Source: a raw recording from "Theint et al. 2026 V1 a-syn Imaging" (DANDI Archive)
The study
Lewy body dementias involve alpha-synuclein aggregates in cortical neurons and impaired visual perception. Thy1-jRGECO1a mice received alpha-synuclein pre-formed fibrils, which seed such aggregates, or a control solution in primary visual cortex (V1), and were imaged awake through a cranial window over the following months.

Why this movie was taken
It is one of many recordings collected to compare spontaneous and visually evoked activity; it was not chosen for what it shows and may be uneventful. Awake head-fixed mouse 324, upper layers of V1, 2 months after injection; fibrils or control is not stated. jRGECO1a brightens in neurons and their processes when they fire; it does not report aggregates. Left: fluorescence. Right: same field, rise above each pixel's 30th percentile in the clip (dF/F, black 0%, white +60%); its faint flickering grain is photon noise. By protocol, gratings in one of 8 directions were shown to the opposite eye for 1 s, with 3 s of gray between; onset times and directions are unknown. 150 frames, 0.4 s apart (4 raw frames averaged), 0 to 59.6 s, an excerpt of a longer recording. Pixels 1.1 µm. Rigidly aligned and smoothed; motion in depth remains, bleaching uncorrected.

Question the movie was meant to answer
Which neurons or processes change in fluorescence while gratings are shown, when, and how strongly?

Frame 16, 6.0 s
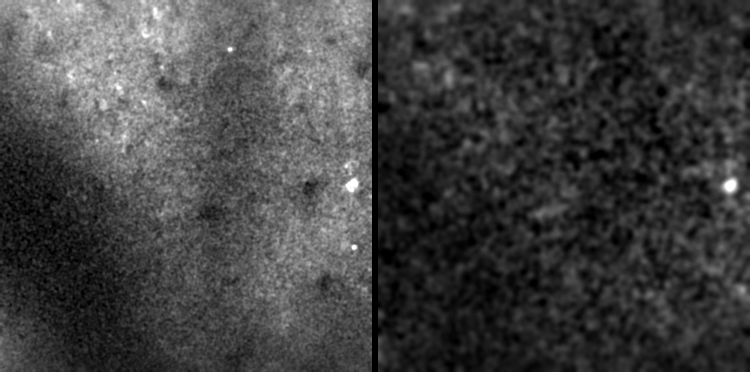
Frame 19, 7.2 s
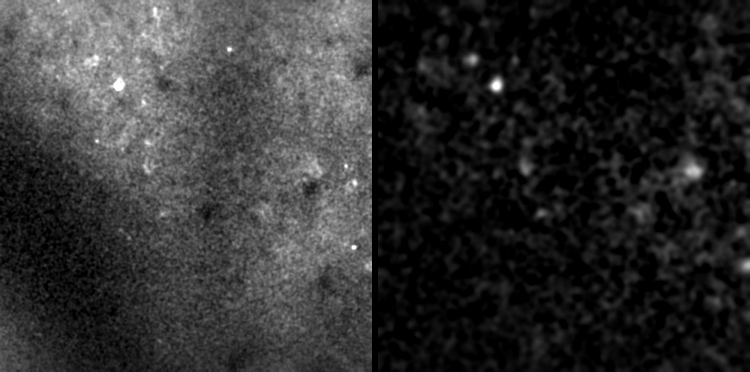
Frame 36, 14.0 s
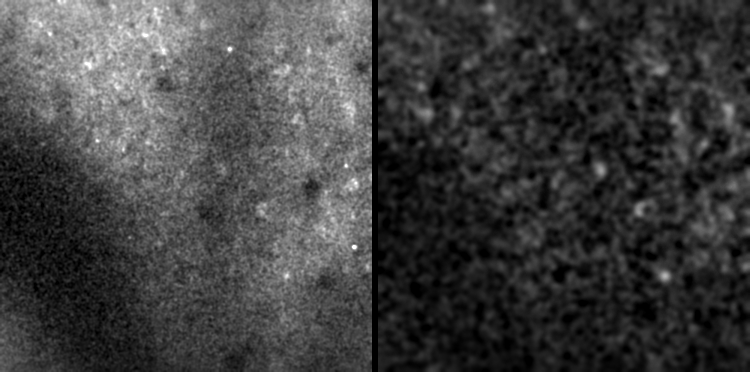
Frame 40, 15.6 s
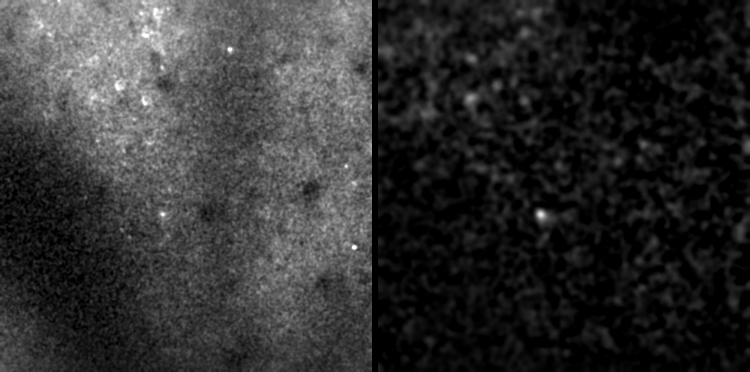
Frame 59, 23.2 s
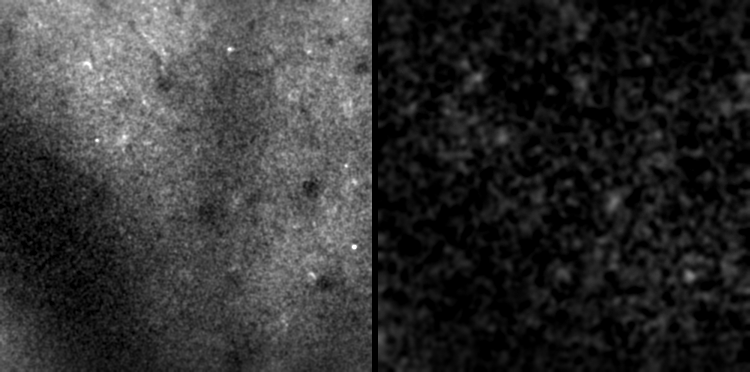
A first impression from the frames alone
Two elements recur at 16 s (four gratings), 8 s out of step with each other, as orthogonally tuned cells would in an ordered direction series. Seen: the margin soma is strong at 6.0, 22.0 and 38.4 s, all in neuropil waves, and is active again at 52.8-54.4 s, where a fourth 16 s step would fall, although that burst starts about 1.2 s early. A different element, the one with a short tapering process at 30.4 s, appears at the same site at 14.0 s as a partial ring and at 30.0-30.4 s. These two times are also 16 s apart and lie midway between the margin soma's bursts. Established: many V1 cells respond to one orientation and so to two opposite directions. Inference: if the eight directions were shown in order, opposite directions come 16 s apart and orthogonal ones 8 s apart, so both elements could be orientation-selective with orthogonal preferences. Against this, the margin soma also fires at 28.0 and 44.4-48.4 s, the mid element also shows weakly at 0.0 and 40.8 s, and the stimulus order is unknown.

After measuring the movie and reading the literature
Active-cell patterns return after eight gratings
In mouse visual cortex the pattern of active cells came back eight gratings (32 s) later in three of four grating movies, and marginally in the fourth, which suggests that the gratings were replayed in a fixed order; the two cells first pointed out do not stand out as returning every 16 s, but another cell does.

Many V1 neurons prefer one orientation and so answer two opposite directions. If directions advanced in order, such cells would fire every fourth grating, here every 16 s. The first reader proposed this from two cells, half a period apart.

The stimulus log is missing and the source paper could not be read, so tuning itself is untested. What can be tested is recurrence, and for the named pair it fails. Their events are real, including the predicted mid-element event at 46 s, but both cells fire off the grid: the margin soma at 28 and 44.4-49 s, the mid element at 0.4, 7.6-8 and, most strongly, 41.2 s. Corrected over 60 regions, p is 0.999 and 0.12, and their responses are not opposed (r=-0.07).

One other soma of the 60, at (221,170), behaves as proposed: 15-19% at 14, 30 and 46 s and at most 4.3% at the other twelve gratings (corrected p=0.001). As a group the cells do not show a clear 16 s excess here (6 of 60, 3 expected, p=0.087), and the population value is p=0.13 after correcting for response phase. It is p=0.016 in mouse 465 and 0.94 in 641. That opposite directions lie four apart is thus possible, not shown.

Recurrence after eight gratings is better supported. It is clear in three of four grating movies, from two mice (6, 6 and 7 of 7 pairs alike; phase-corrected p=0.0007, 0.002, below 0.001), marginal in the fourth (5 of 7, p=0.044), and not found in two spontaneous movies, where a planted cycle of 0.5 SD was detected. It survives removal of motion and field brightness, and frames 32 s apart share no noise that would betray splicing.

Its limits matter. Each clip holds one repeat, seven pairs. About ten cells carry most of it, and in this movie the count of recurring cells is not above chance (6 of 60, p=0.09). In two movies the match at 48 s, from three pairs, is as high or higher.

The likely reading, inferred, is that the eight directions were replayed in the same order and that ordinary direction tuning did the rest. Tuning in this line is known (PMC6181368), as is identifying direction from population patterns (PMC4040453). What remains is a property of the protocol, which the log or the paper's Methods would settle.

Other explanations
1. Re-randomised order, 16 s pattern chosen by eye. For the named pair this stands (corrected p 0.999, 0.12): about 60% for the margin soma, about 35% for the mid element. For the 32 s repeat in the three clear movies: about 8%, since the 32 s match is hard to get from fresh random orders.

2. Fixed but shuffled order. For: 641 shows raised similarity at 12, 20 and 44 s and none at 16 s, unlike a constant step. Against: weak 16 s excess in 324 and 465. About 35% for main, about 75% for 641.

3. Arousal or running bursts. Probably feed the margin soma's 44.4-49 s burst, when the field is bright. Against as the cause of the 32 s match: frame mean removed, field brightness and shift regressed out, p stays 0.0003. Locomotion was not recorded in these files. About 5%.

4. Motion, splicing or averaging. Shift SD at most 0.11 px; pixel-noise correlation at 32 s is -0.008 to 0.004, with no pair of frames that far apart above 0.073. Below 2%.

5. Learned sequence expectation. Untested; about 3%.

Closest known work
Nearest opened: PMC4040453 (passages). Same: V1 calcium populations, eight directions, response patterns identify the direction, and opposite directions give two-peaked responses. Differs: directions known, no recovery of an unknown order. Left as new: only that the order in these files appears to repeat after eight, a fact about this protocol, not biology.

PMC6181368 (passages): Thy1-jRGECO1a mice, V1, eight drifting directions, tuned cells. Same indicator and stimulus type; known stimuli.

PMC6448874 (passages): eight directions, pseudo-random order unique to each experiment; differs from the repeat inferred here.

PMC10849505 (passages): V1 under trained fixed sequences, with omission responses. Relevant only if order is fixed; no omission was tested here.

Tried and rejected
Measurements against my reading:
- Lag-8 match rests on few cells. Without the ten that carry it most (a selection that lowers it by design) the mean falls from 0.150 to 0.008 (main), 0.167 to 0.012 (324, 1 month), 0.272 to 0.109 (641), 0.037 to -0.074 (465). No single cell or pair carries it, except in 465, where dropping one pair leaves 0.003.
- Cells above own limit at 32 s: 6 of 60 (p=0.09), 8 (0.026), 9 (0.006), 11 (0.0015); spontaneous 5 (0.19) and 3 (0.53).
- 32 s is not always the highest lag: 48 s equals or exceeds it in 324 at 1 month (0.30 vs 0.28) and 465 (0.27 vs 0.17), from three pairs.
- Lag-8 partner was best match in 8, 4, 10 and 3 of 14 gratings; spontaneous 1 and 0.
- 465: activity-blind grid p=0.09, top 30 regions p=0.094; no clear 4 s field rhythm (main period 3.23 s).
- 16 s in main is significant at 1 of 10 phases (0.037).
- One order common to recordings: not supported; 0.42 at zero shift but 0.59 at another (main vs 324, 1 month), -0.23 (main vs 641).

Could processing make it? Averaging four frames blurs 0.4 s, and per-pixel scaling is fixed over time, so neither creates a 32 s match; no repeated frames at that lag. Excerpting limits the test to one repeat. Regions were chosen by activity; a blind grid agrees in 3 of 4 grating movies. The phase for movie 627 was arbitrary in a check, fixed by rule in a check, and all phases scanned in a check.

